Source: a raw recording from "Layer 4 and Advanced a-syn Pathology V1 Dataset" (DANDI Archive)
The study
Alpha-synuclein preformed fibrils, which seed Lewy-like aggregates, were injected into mouse primary visual cortex (V1), and neuronal calcium was imaged there in living mice, in layer 4 at 3-6 months and in another line at a later stage.

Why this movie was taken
It is one of many runs collected to follow activity after injection; nobody chose it for its content. It is a spontaneous activity run 5 months after injection in a live Scnn1a-Cre:GCaMP8s mouse; the file does not say whether it received fibrils or was a control. Two-photon imaging shows GCaMP8s, mainly in layer 4 excitatory neurons, brighter when they fire; aggregates are not labelled. Left: fluorescence, fixed contrast. Right: same field, rise above each pixel's 30th percentile in this clip, 0% (black) to +109% (white); fine speckle is noise, embossed edges are tissue motion. The clip covers 59.6 s in 150 frames, 0.4 s apart, each averaging 4 raw frames (10 per second), so faster events are blurred. It is an excerpt (raw frames 1583-2182 of 3000), downsized, rigidly aligned and smoothed; bleaching is uncorrected. Scale is not recorded; the picture may be rotated or mirrored.

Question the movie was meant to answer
What calcium activity, if any, do the labelled V1 neurons show during a spontaneous run, and how is it distributed across cells and time?

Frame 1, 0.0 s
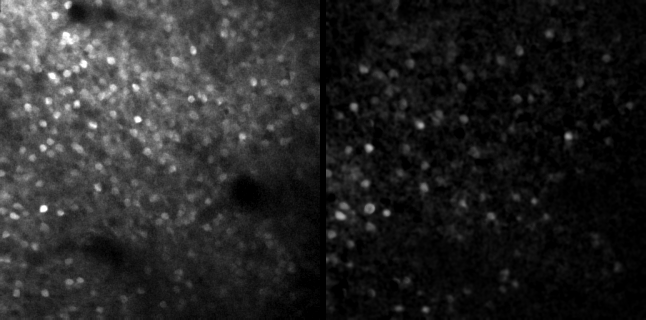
Excitatory neurons of layer 4 in mouse V1 pack this field as small, round, closely spaced somata, set in a hazy glow probably from their dendrites, axons and out-of-focus neighbours; jGCaMP8 indicators are known for strong neuropil signals (PMC10060165). Large dark gaps are most likely blood vessels or their shadows. In V1 generally, these cells receive both thalamic and intracortical excitation (PMC5199194) and are restrained by local inhibitory neurons, which are not the main labelled population here. When a neuron spikes, calcium enters through voltage-gated channels and binds GCaMP8s, so its soma brightens, then fades as calcium is cleared. The run asks how this firing is shared among cells during spontaneous activity; aggregates are unlabelled and treatment is unknown, so pathology cannot be read from it.

At the start, the network is already active but sparsely so: a few dozen separate somata, roughly one in eleven of those sampled, stand above their own low baseline, mostly modestly, while many cells that are bright in raw fluorescence show little rise, so their brightness probably reflects expression or resting calcium. One active cell forms a ring, as expected if the indicator is kept out of the nucleus. Active cells lie among quiet ones without a solid patch, arguing against a field-wide synchronous event now. They are no commoner among the cells in brightly labelled tissue than elsewhere, so labelling strength does not by itself explain who is active.

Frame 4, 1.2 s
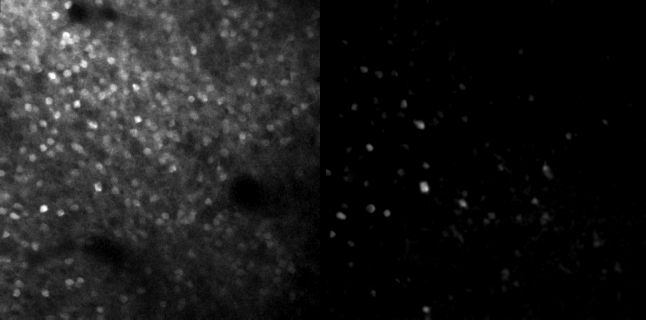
Most of the layer 4 cells that were active at the start are now quietening, while one neuron fires anew, so activity is being handed between individuals rather than rising together. The number of somata standing clear of their surroundings roughly halves by 1.2 s. The ring-shaped cell holds its signal to 0.4 s, then loses most of it in one step and partly recovers by 1.2 s, as expected if spiking pauses, calcium is pumped out of the cytosol, and a few spikes follow. One modestly raised soma dips with the surrounding tissue at 0.8 s and brightens sharply by 1.2 s while the cells around it dim, probably a short burst of spikes. Two others rose earlier, at 0.4 s, and had weakened by 1.2 s.

The tissue between somata dims too, by about 14% over the interval and by a similar fraction in bright and dim areas, which is why almost no rise is left there. Fewer active axons and dendrites could explain this, meaning the opening frame included a weak shared component. The tissue shifts by less than a cell's width and the pattern of quiet cells stays as sharp as before, so blur or a marked focus change is unlikely; because quiet somata dim as well, a general brightness change is harder to exclude.

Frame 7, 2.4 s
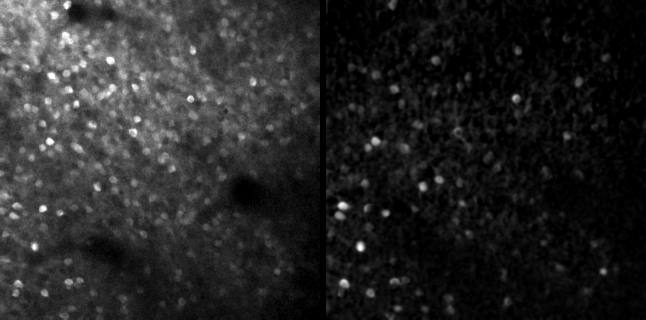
The layer 4 population becomes active again, with some cells rising together and others joining in turn. Between 1.6 and 2.0 s three widely separated somata climb from little signal to strong in the same 0.4 s step, including one near the edge of the brightly labelled area that is among the strongest by 2.0 s and holds there, probably a burst followed by further spikes or slow calcium clearance. Common input could align them, but three cells may also coincide by chance. A neighbouring pair splits: one cell brightens steadily over the interval, while its partner, already active, changes less. Elsewhere one soma peaks at 1.6 s and fades as a nearby cell rises, so close neurons need not fire together. That fading soma is the one that burst at 1.2 s; it loses about half its signal over 0.8 s, slower than these onsets.

The tissue between somata brightens by about 13% in one step by 1.6 s and stays there. Shared input driving weak activity in dendrites and axons is the simplest reading, because the displacement is small and the pattern of quiet cells is no sharper or more blurred than before. A general brightness change remains possible, but the strong, individual somatic rises do not depend on it.

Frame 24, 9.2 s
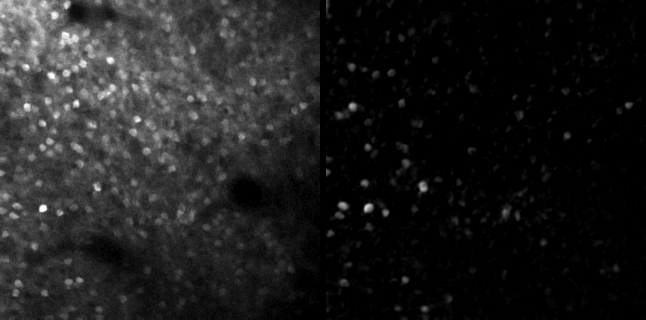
Layer 4 keeps its activity sparse over these seven seconds by turning over the active cells, with one loose cluster of onsets near 6 s and some neurons firing again rather than dropping out. In one adjacent pair, the stronger cell brightens again to a peak at 4.0 s and then fades within about 1.5 s, while its partner peaks at about 4.4 s and stays raised longer, so these neighbours have different firing histories. Another soma jumps from faint at 4.8 s to strong at 5.2 s, then fades over about 3 s, consistent with a short burst followed by slower calcium clearance and perhaps a few further spikes. Between 5.2 and 6.0 s several more somata rise, among them the earlier ring-shaped cell and two that had been nearly silent; shared input is plausible, though their sizes and decays differ. Other cells active at 2.4 s dim, then brighten again before 9.2 s, probably with second bursts. One strongly active soma stays raised almost throughout, dipping at 5.6 s, which suggests repeated spiking.

The haze falls by 3.6 s, returns in streaks around 4.8–5.6 s, reappears more diffusely at 8.0 s and is nearly gone at 9.2 s. Slight tissue motion explains the streaks; the diffuse rises are probably shared dendritic and axonal activity.

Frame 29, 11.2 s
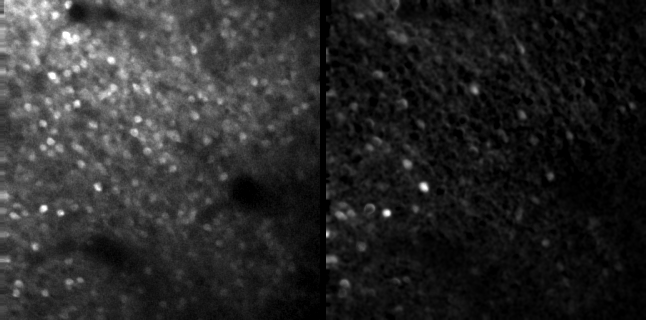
Layer 4 again passes activity between individual neurons. One soma, modestly raised at 9.2 s, jumps to near the top of the display range by 9.6 s and stays high to 11.2 s, suggesting a burst followed by continued spiking, since other cells fade sooner. Close by, a strongly active soma declines from 9.6 s while its neighbour rises sharply at 10.4 s and stays bright. Opposite timing need not mean one inhibits the other; separate inputs would look the same. A cell beside the large dark gap switches on at 9.6 s and has largely faded by 10.8 s, probably after a briefer burst.

At 11.2 s a weak rise fills the spaces between somata, about 10% above the level at 10.4 s, leaving many cell bodies as dark holes. The tissue moved strongly at 10.8 s, blurring that moment, and remains displaced sideways by about 1% of the field width at 11.2 s. The pattern of quiet cells is sharp again once the displacement is allowed for, so sideways motion accounts for the crescents but not for the extra light between cells. Shared activity in dendrites and axons, perhaps with a change in arousal if the animal moved, is a plausible cause; a small focus change is still possible. The fading cell's ring is uncertain, because neighbours show similar crescents.

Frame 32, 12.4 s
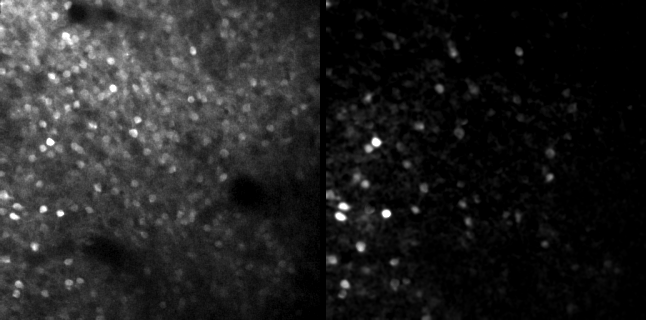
Layer 4 now recruits several neurons within one step, the most coordinated onset so far, though still confined to a minority of cells. Between 11.2 and 11.6 s at least five separate somata rise strongly, and a few weaker ones with them, most of them toward one side of the field and not only in the brightest labelling. This is more simultaneous onsets than the same cells would be expected to produce if they fired independently, so shared input or mutual excitation is likely. Two then gain partners: an adjacent cell brightens gradually beside one, and the other's neighbour becomes strong by 12.4 s. A further cell, already strong, dips slightly and brightens again, probably with renewed spiking, while another strong cell fades over about 0.8 s.

The recruitment coincides with the tissue settling back after its displacement, which may have shifted the apparent onsets by a step. But the surrounding pattern of quiet cells is matched normally at 11.6 s, and the main rises persist once the tissue is steady, and also in raw fluorescence, which favours real firing. If the animal moved, a change in arousal might have recruited these cells. The haze thins as the tissue settles, so it could be a brief arousal-linked neuropil signal or a small focus change.

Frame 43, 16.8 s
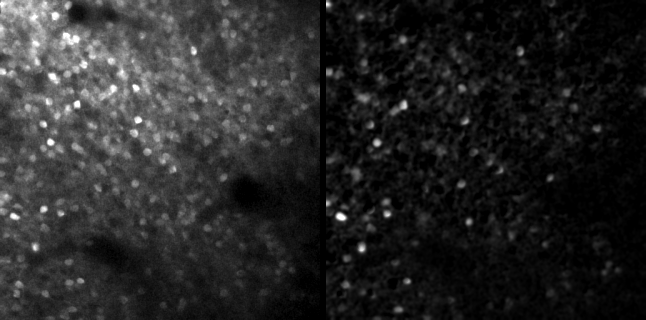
The neurons recruited near 12 s decay separately, so their clustered onset does not lead to a lasting shared state. Two of the strongest somata stay high until about 15.2 s and fade clearly by 16.8 s; such long plateaus suggest continued spiking, since other cells fade within about a second. In an adjacent pair, both cells dim by 13.2 s, but one brightens again by 14.0 s and remains strong while its partner keeps fading, probably because only one fired again.

Other neurons join at their own times. One soma in the dimmer tissue builds from modest at 12.4 s to strong by 14.8 s, holds to about 15.6 s and then declines. Another is silent until 15.6 s, appears at 16.0 s and is intense at 16.4 s, then weakens at once, a brief burst with a weaker rise beside it that could be a neighbour or a process. A blurred patch peaks near 15.2 s, perhaps an out-of-focus cell.

The crescents from 16.0 s fit slight renewed tissue motion better than a population event.

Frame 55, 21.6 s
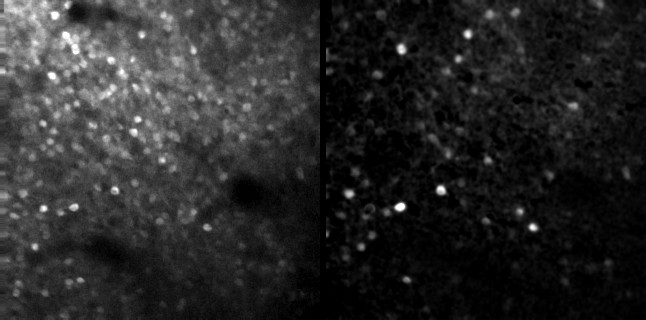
Layer 4 stays sparsely active until 20.8 s, with individual firing histories, and then recruits a new group almost together at 21.6 s. One strong soma at the edge of the field, still high at 17.6 s, dims gradually through 20.8 s, suggesting reduced spiking and calcium clearance. Another soma peaks near 17.6 s and then weakens. One cell of a touching pair fades, brightens again at 18.4 s and is weak by 19.2 s, probably after a brief further burst. A different soma switches on by 18.4 s and remains raised for over three seconds, while one nearby becomes strong by 20.0 s. Two others climb from 20.0 to 20.8 s.

At 21.6 s at least four widely separated somata, all near baseline at 20.8 s, become strong in both raw fluorescence and relative rise within essentially one 0.4 s step, while several previously raised cells weaken. As at 11.6 s, more cells start together than independent firing would predict, and again the tissue is being displaced, so movement and a burst of common input may go together. A shift in focal plane is the rival: surrounding quiet cells keep their contrast, but their pattern matches a little less well than usual. Whether these new signals decay smoothly would help distinguish the two.

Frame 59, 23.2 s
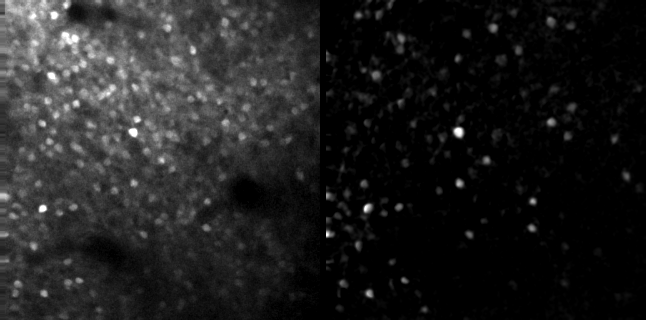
Layer 4 lets the cells that lit up at 21.6 s fade while new neurons take over. All four of those strong somata dim over about 0.8 to 1.6 s, each at its own rate, while the tissue stays displaced through 23.2 s. Smooth decay without the tissue returning favours calcium clearance after real firing over a brief exchange of focal plane, although continued drift in depth could still contribute.

One central neuron brightens by 22.0 s, dips slightly at 22.4 s, then climbs further and stays near the top of the range at 23.2 s, in raw fluorescence as well. Renewed spiking on a cell already somewhat raised would explain this. A nearby soma peaks around 22.0–22.4 s and then declines, another rises gradually from 22.4 s, and a cell near the field's edge peaks at 22.4 s before weakening. Elsewhere, a strong cell fades while its close neighbour brightens briefly.

The haze persists to 22.8 s but is largely gone by 23.2 s, while separate somata remain raised. Whether shared neuropil activity or focus caused it, these somatic signals do not depend on it.

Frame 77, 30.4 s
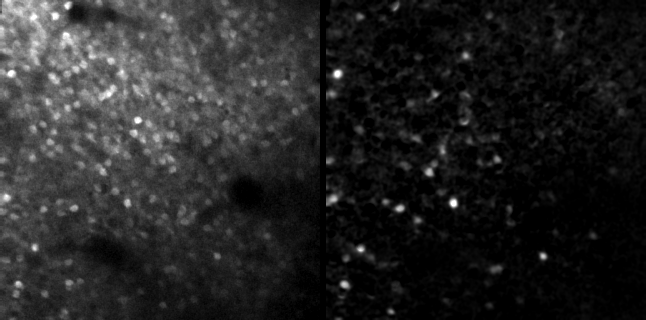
Layer 4 falls into its quietest spell so far, then a different minority of neurons starts firing. The somata standing clear of their surroundings drop from about 27 of the sampled cells at 23.2 s to two or three at 26.8 s, and the tissue between them dims by about 15% over the same time. The central neuron fades over two to three seconds, consistent with calcium clearance as spiking wanes. The displaced tissue is back in place by 24.4 s, and through the lull quiet cells form the same sharp pattern with most of their contrast, so a focus change is a poor explanation. A shared fall in excitatory drive, silencing somata and neuropil together, fits better.

Activity returns abruptly. One soma in the dimmer tissue stirs by 27.2 s; at 27.6 s the tissue between cells brightens by about 12% in a single step, and two other widely separated neurons start to rise with it. All three are strong by 29.2 s and still raised at 30.4 s. A fourth, bright at 24.4 s and declining through the lull, peaks again at 28.8–29.6 s, probably with a second burst. The shared step makes common input likely, but most cells stay quiet.

The dark somata and crescents at 30.4 s reflect slight renewed motion over a modest neuropil signal.

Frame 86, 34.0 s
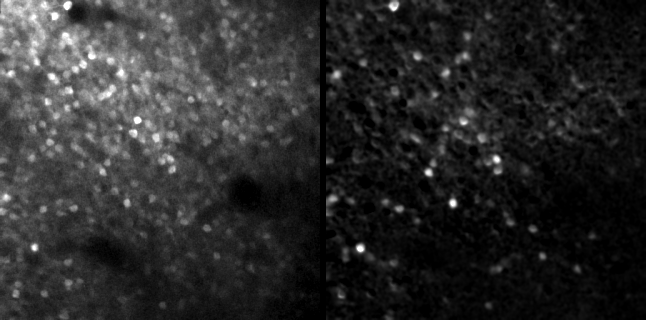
Layer 4 replaces part of the group that recovered together after the lull, while a few cells fire repeatedly. A neuron in the dimmer tissue weakens within about a second; the one at the field's edge fades more slowly, over about 1.6 s, and stays moderately raised to 34.0 s. One strong soma dims by 31.6 s, then returns to near the top of the range by 32.8 s and stays high, probably with a second burst.

Neighbours again keep separate histories. In one touching pair, the already active cell peaks around 32.4–32.8 s and stays raised; its partner climbs to a peak near 32.0–32.4 s and then fades. In a second pair, one cell jumps between 32.0 and 32.8 s and remains strong, while its partner rises less. These somatic peaks fall close to a brief brightening of the tissue between cells at 32.8 s, so shared input or mutual excitation may be at work, but the differing decays suggest each cell's own spiking sets its duration.

Another soma builds through 33.6 s to 34.0 s. The strong cell beside the vessel at 34.0 s is less certain, because streaky mesh marks slight renewed tissue motion.

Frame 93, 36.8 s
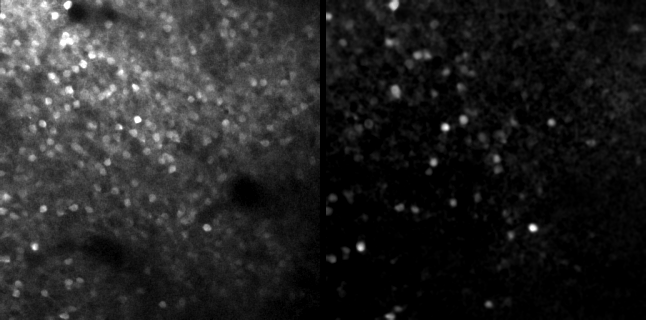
Layer 4 enters one of its busiest stretches so far, with about 40 of the sampled somata raised around 35 s, and within it passes firing between close neighbours. In one touching pair, the active cell fades steadily and its partner becomes strong by 36.0 s, then weakens by 36.8 s. Nearby, a central soma peaks around 35.2–35.6 s and declines as a neighbour climbs to strong by 36.4 s. Sequential excitation could produce such handovers, but staggered separate inputs would look the same.

A neuron in the dimmer tissue rises in steps from 35.2 s to near the top of the range at 36.8 s, in raw fluorescence too, suggesting accumulating spikes rather than one burst. A previously strong soma fades over about 1.5 s, as expected when calcium clearance outpaces new entry. The vessel-side cell stays raised after the motion mesh clears, which makes real firing likely.

The tissue between cells stays about 6% above its usual level from 34.8 to 36.4 s, then falls back in one step by 36.8 s. The tissue is steady and its fine pattern is no less sharp across that fall, so sustained neuropil activity that ends quickly, as the extra somata also quieten, is more likely than a focus change.

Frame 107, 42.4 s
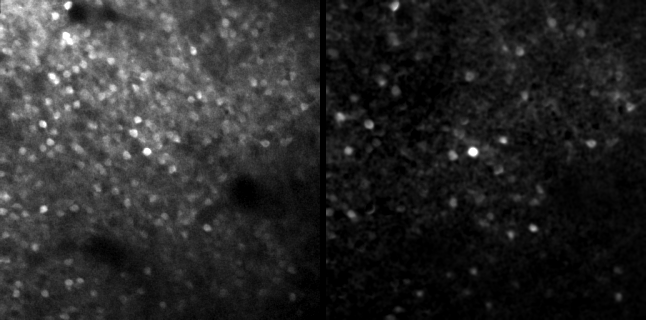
Layer 4 slides into a second, milder lull, then fires again through a largely different set of cells. One strong central neuron peaks near 37.6 s and fades to a weak signal by 39.6 s, while another, strong at 36.8 s, dims over the same period, consistent with calcium clearance after their bursts. By 40.4 s few somata remain clearly raised and the tissue between them is about 6% below its usual level. A shared fall in excitatory drive could explain this. Crescents mark slight motion at 40.4 s, but at 39.6–40.0 s the tissue is steady and its fine pattern especially sharp, so a focus change is not needed. The neuron in the dimmer tissue stays strong through the lull and weakens only by 41.6 s, suggesting prolonged spiking.

Recovery comes in steps in one central soma: a small rise at 39.6–40.4 s falls back by 41.2 s, then the cell climbs through 41.6 and 42.0 s to the top of the range by 42.4 s, also in raw fluorescence, probably as spikes accumulate. A close neighbour and several scattered cells rise by 42.4 s, perhaps through common input, and the tissue between cells brightens with them, as shared neuropil activity would.

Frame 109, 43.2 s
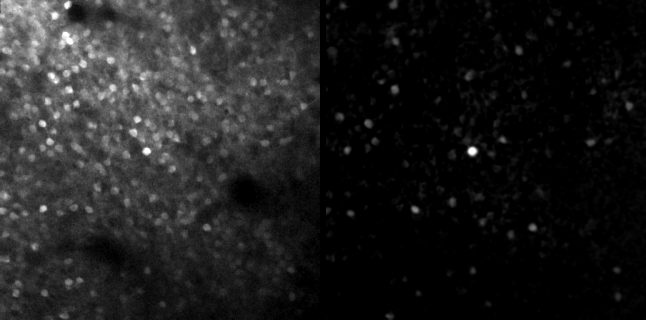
Layer 4's second recovery is short-lived for most of its cells, while the central neuron keeps its calcium high. Its soma stays at the top of the range from 42.4 to 43.2 s, probably because spiking continues, though clipping there could hide a slow rise or fall. Its close neighbour fades to a weak signal by 43.2 s, and several scattered somata raised at 42.4 s also dim, so any common input was probably brief. One soma goes against the trend, switching on at 42.8 s and remaining moderately raised at 43.2 s, likely after a small burst.

The tissue between somata dims by about 11% over the same 0.8 s. Waning shared activity in dendrites and axons fits, since the quiet cells keep nearly all their contrast and their pattern stays sharp, as a focus change would not allow easily. Because this haze also adds to the somatic signal, its loss may exaggerate the quietening of weakly active cells, but it cannot explain the new onset.

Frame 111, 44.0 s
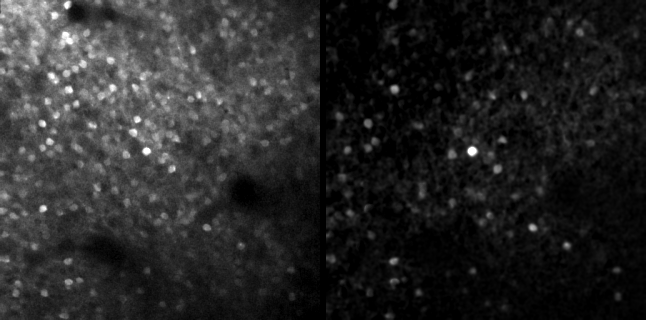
Layer 4 starts to recruit again within a second of quietening, through a few new neurons rather than the whole population. A soma near the persistently active central neuron has almost no signal at 43.2 s, rises by 43.6 s and is stronger at 44.0 s. A cell in the dimmer tissue follows the same two-step course, as expected if spikes add calcium faster than it is cleared. Other neurons become clear only at 44.0 s, while one in the outer labelled tissue peaks at 43.6 s and is already weakening. A previously raised soma is nearly gone by 44.0 s, so turnover continues. The central neuron stays at the top of the range, probably still spiking.

A weak rise also spreads between somata, about 10% in 0.8 s, weakest in the most brightly labelled region and sparing the vessel shadow. With little displacement and an almost unchanged fine pattern, shared dendritic and axonal activity is the likeliest source; a small change in depth cannot be ruled out.

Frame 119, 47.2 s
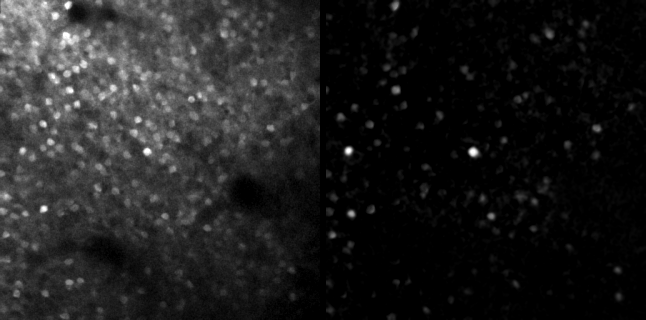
Layer 4 adds a second strongly active neuron to the persistent central one, while weaker recruits come and go. A soma in the brightly labelled region is faint at 44.0 s, stronger by 44.4 s and near the top of the range by 45.2–45.6 s, in raw fluorescence too, and remains there through 46.8 s. With the central neuron still high after almost five seconds, both probably keep spiking, since other cells fade sooner. A third soma becomes strong by 45.6 s, holds to 46.8 s and is only moderate by 47.2 s. One neuron peaks briefly at 46.0 s and is nearly gone by 47.2 s, probably after a small burst. The 44.0 s recruits in the dimmer tissue fade over one to two seconds.

The haze persists to 46.8 s, then the tissue between cells drops by about 9% in one step at 47.2 s as weak somata dim together. The tissue barely moves and the quiet cells keep their pattern and contrast, so shared dendritic and axonal activity probably ended rather than the focus changing. The two strong neurons persist, so their activity does not depend on that background.

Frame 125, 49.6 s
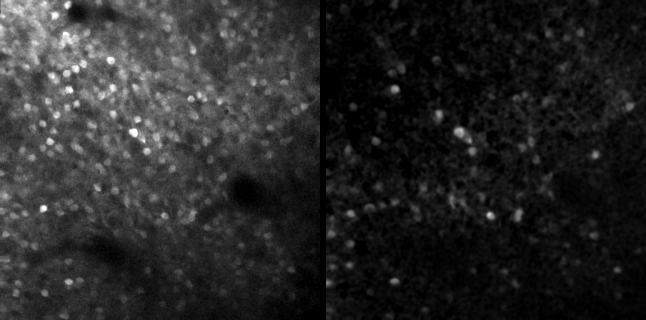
Layer 4 drops into a third lull as its two persistently active neurons lose calcium, then resumes mostly through other cells. The central soma falls from 47.2 to 48.4 s and then levels off at a moderate signal through 49.2 s, probably with some spiking still going on, while the second strong cell keeps fading and is weak by 49.2 s. Such falls fit waning spiking and calcium clearance, and few other cells are clearly raised by 48.4 s, when the tissue between them is about 10% below its usual level.

Before the haze returns, a soma in the dimmer tissue brightens from 48.4 s and a neuron near the central one appears at 48.8 s as a faint ring. That ring becomes intense by 49.2 s, in raw fluorescence too, probably during a burst, with cytosolic indicator surrounding a dark nucleus, and a close neighbour brightens in the same step. By 49.6 s the ring has filled in and a small touching spot brightens, perhaps a neighbour or process.

The tissue between cells also jumps by about 10% at 49.2 s, outlining dark somata and sparing the vessel shadow. It does so with almost no displacement and no loss of sharpness, so shared neuropil activity accompanying this recruitment is more likely than motion or focus.

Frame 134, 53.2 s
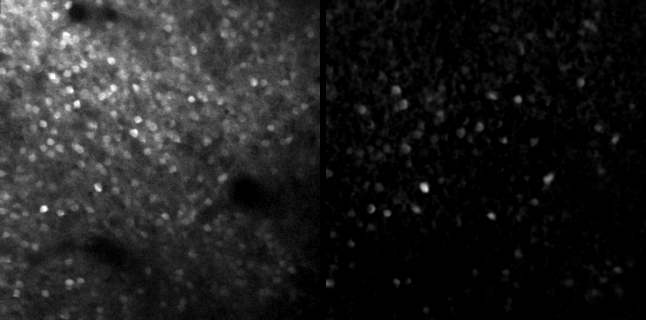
Layer 4 carries its recovery forward through staggered, seconds-long activity in a few neurons. The cell that became intense at 49.2 s holds a moderate signal to 50.8 s and then fades, weak by 52.0 s, consistent with a burst, some further spikes and then calcium clearance. Its small touching spot fades with it, which fits a process of the same cell but does not exclude a co-active neighbour.

Meanwhile, one soma climbs from faint at 49.6 s to near the top of the range by 50.8 s, holds to about 52.0 s, then declines while a nearby cell rises modestly at 52.8 s. Another, already active, peaks at 50.8 s and fades slowly. A third builds from about 51.2 s, dips at 52.4 s and is strongest at 52.8–53.2 s, in raw fluorescence too, suggesting renewed spiking on calcium not yet cleared. A cell beside the large dark gap also strengthens, to a peak at 52.4 s.

The haze stays level through 52.8 s and then falls by about 6% at 53.2 s, just after slight motion streaks. The fine pattern of the tissue is unchanged, so a fall in neuropil activity is likely, with motion adding little. The slow, independently timed somatic rises are better explained by firing.

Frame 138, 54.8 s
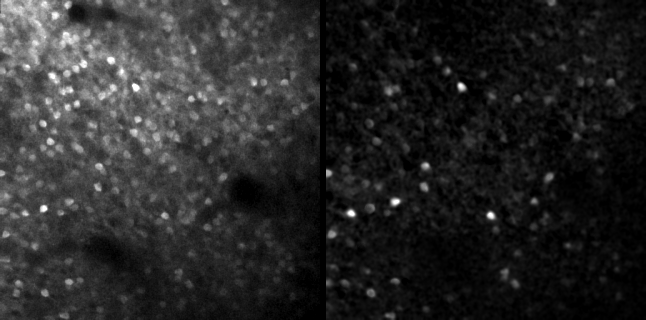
Layer 4 recruits a new active group over about a second, with the onsets staggered. The cell that was strongest at 53.2 s falls by more than half by 54.0 s, then brightens a little again by 54.8 s, suggesting that some spiking resumes. Meanwhile, one neuron in the brightly labelled region jumps from faint at 53.6 s to near the top of the range at 54.0 s, holds at 54.4 s and is slightly weaker at 54.8 s, in raw fluorescence too, probably a burst with some continued firing.

Three others come close to the top of the range together at 54.8 s by different routes: one climbs from 53.6 s, another appears only at 54.4 s, and a third, already moderately active, rises sharply after 54.4 s, likely with a second burst. A soma near the fading cell also strengthens. Shared input or mutual excitation could make their peaks converge, but most cells stay quiet and the number starting together is within what chance could give.

Haze returns with slight motion streaks at 53.6 s and changes less afterwards, so the later somatic rises are unlikely to be mere displacement.

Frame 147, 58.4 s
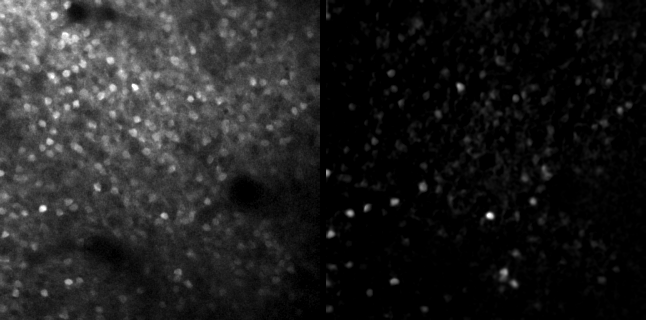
Layer 4 reaches its busiest stretch so far and then winds down, each neuron on its own schedule. More than 50 of the sampled somata stand clear of their surroundings at 56.4 s, still only about one in seven, and the tissue between cells stays about 8% above its usual level from 55.2 to 56.4 s, so a shared rise in drive is likely. Of the group that was strong together at 54.8 s, one soma stays at the top of the range through 57.6 s and dims only slightly by 58.4 s; a second holds near the top to 57.2 s and then falls; both probably keep spiking. A third fades gradually from about 55.2 s, as expected when calcium clearance outpaces new entry. The fourth, in the brightly labelled region, becomes weak by 56.8 s and brightens again at 57.6–58.0 s, likely with another burst.

New cells join in turn. Two central neighbours rise by 56.0 s and fade over the next one to two seconds; another soma is strongest around 56.8–57.2 s. A close pair at the tissue's edge brightens together, peaking near 57.2 s, which could mean shared input or one cell exciting the other.

The haze thins from 56.8 s and is below its usual level by 58.4 s. Crescents then mark slight motion, but the decline began with the tissue steady, so it is probably neural.

